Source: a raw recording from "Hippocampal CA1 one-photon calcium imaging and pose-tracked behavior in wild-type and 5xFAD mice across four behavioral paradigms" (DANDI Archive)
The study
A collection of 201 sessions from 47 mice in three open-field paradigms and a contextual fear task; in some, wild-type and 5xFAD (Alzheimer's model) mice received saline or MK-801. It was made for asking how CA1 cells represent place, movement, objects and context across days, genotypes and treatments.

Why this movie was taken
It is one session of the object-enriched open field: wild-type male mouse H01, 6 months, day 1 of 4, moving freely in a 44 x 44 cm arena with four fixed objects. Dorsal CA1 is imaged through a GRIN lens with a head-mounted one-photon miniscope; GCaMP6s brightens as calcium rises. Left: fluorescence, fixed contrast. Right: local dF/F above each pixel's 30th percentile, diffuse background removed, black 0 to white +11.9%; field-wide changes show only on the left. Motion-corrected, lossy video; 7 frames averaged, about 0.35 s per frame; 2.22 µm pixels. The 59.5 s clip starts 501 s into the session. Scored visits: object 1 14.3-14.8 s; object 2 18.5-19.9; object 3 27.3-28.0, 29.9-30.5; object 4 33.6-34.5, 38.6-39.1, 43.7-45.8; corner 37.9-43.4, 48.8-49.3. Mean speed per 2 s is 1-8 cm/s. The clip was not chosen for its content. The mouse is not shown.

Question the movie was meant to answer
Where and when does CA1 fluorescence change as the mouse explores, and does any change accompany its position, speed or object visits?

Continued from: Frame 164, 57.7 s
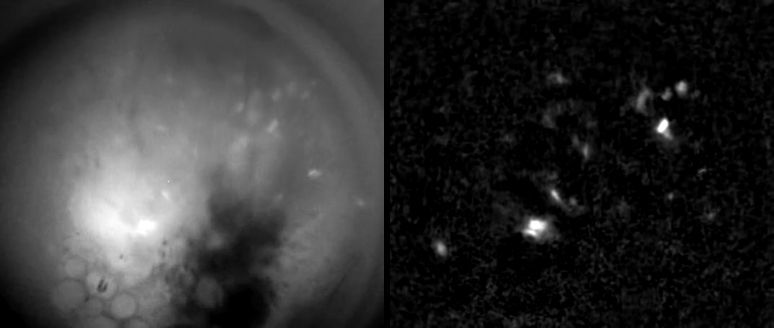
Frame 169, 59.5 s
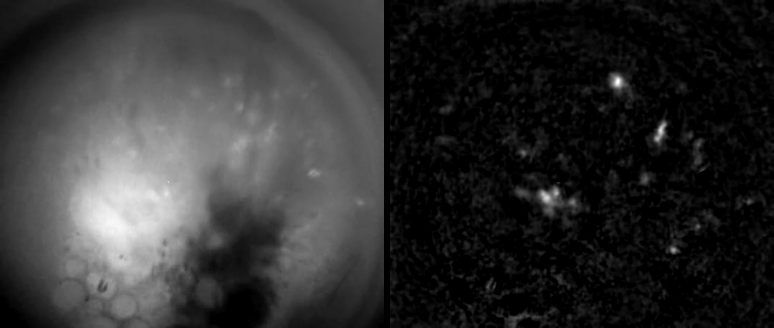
CA1 ends the clip with another relay. The glow source and the far lower-left cell, which brightened together, now also fade together, both weak by 58.8 s. This adds modest support for a shared brief drive, followed by calcium clearance and slow GCaMP6s decay. The upper-right cell broadens to a peak around 58.1-58.5 s, then thins to a dim streak by 59.5 s; its wider base probably includes a process or neighbour.

A tailed cell at the glow's upper right edge builds from 57.7 s to a peak at 58.5 s, clear even in raw fluorescence, then gives way to several weak spots by 59.5 s. An upper cell appears at 58.8 s and leads at the end. Streaks at the lower margin suggest late movement, which may blur these last shapes.

No visit is scored here. Across the clip, cells fired both during and outside visits, and object 4 drew largely different sets, with one source shared by its first and third visits, so no clear object code emerges. The two deepest lulls came when the mouse averaged 1 cm/s, which points to a broad influence of movement; testing place, or speed cell by cell, needs the tracked path.

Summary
CA1 pyramidal cells integrate CA3 and entorhinal input while local inhibition keeps firing sparse. Each spike burst admits calcium, which GCaMP6s reports as a fast rise and slow fall. Throughout the clip, a small, changing minority carried the activity, with most cells near baseline. Early events were staggered (0-8 s), then several cells switched on together at 9.9-10.3 s. A tight group fired in turn around object 1 (14.2-15.2 s), followed by two stronger bursts at 16.3 s. The active set turned over around object 2, thinned to a few cells while the mouse nearly stopped (22-26 s), and grew again around object 3 (27.3-31.2 s). Object 4 visits drew largely different sets, including a strong cluster at 44.3-45.7 s, but one source fired at its first and third visits. Activity ebbed again with near-stillness in the corner (41.8 s). Grouped bursts then came outside visits at 47.1-47.5, 50.7 and 52.4 s, and strong bursts near 57.4-58.5 s. The clip ended with another handover. Shared input, local inhibition and continued spiking probably shaped these relays, but none was measured.

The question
The movie answers this partly. Fluorescence changes at scattered, mostly soma-sized sites, especially above and beside the dark patch, over the glow, and at the upper right and far left, turning over within seconds.

Speed gives the clearest link. Field-wide fluorescence rises and falls with the mouse's 2 s mean speed (r = 0.66 without lag, higher than at all 29 circular time shifts), and five other clips of the dataset give 0.58-0.70. It could be pooled calcium from neuropil and out-of-focus cells; CA1 event rates rise with running in other work (PMC10641898). But areas outside the lens also follow speed (r about 0.4), so light level, blood flow or motion may contribute. Local events follow speed only weakly (active area, r = 0.40): the lulls at 25.9 and 41.8 s come at 1 cm/s, yet the largest burst (47.5 s) comes at 2 cm/s, and 34-36 s is sparse at 7 cm/s.

Visits show no consistent effect. The average signal of 60 sites is the same during and outside visits, and repeat visits to an object are no more alike than visits to different ones. One site fires near objects 2 and 3 and also at 50.7 and 52.4 s without contact. Several joint onsets fall near wall-centre crossings (11.7, 35.1, 47.1, 50.7 s), which suggests place input, but position tuning remains untested without the path.

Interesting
First, three neighbours beside the dark patch switched on together at 47.1-47.5 s but decayed unevenly. Shared input may set onset while individual spiking sets duration. I am moderately sure of the grouping; scattered light could inflate it. Source extraction with neuropil subtraction, then a comparison with time-shuffled traces, would test it.

Second, the lower two of those neighbours, about 46 µm apart, had also switched on together at 35.1 s (r = 0.79 over the clip, 0.47 without the later burst). Both times the mouse was crossing between wall and centre, at 7 and then 2 cm/s, so a shared place field is likelier than speed. A shared field would be chance rather than a map, since CA1 place cells show no local clustering (PMC12933062). By contrast, the pair that rose together at 50.7 and 52.4 s was uncorrelated before 50 s. Confidence is low to moderate, from two events. Whole-session correlations controlling for position and speed would test this.

Third, the right-hand spot stays brighter than its surroundings throughout, its contrast drifting almost threefold over many seconds with little of this explained by residual sideways motion. It could be a tonically active interneuron, which the CAG promoter permits, an overfilled or unhealthy cell, or non-neuronal autofluorescence moving through focus. Confidence in any identity is low. Trace kinetics across days, calcium-independent excitation and post hoc histology would help.

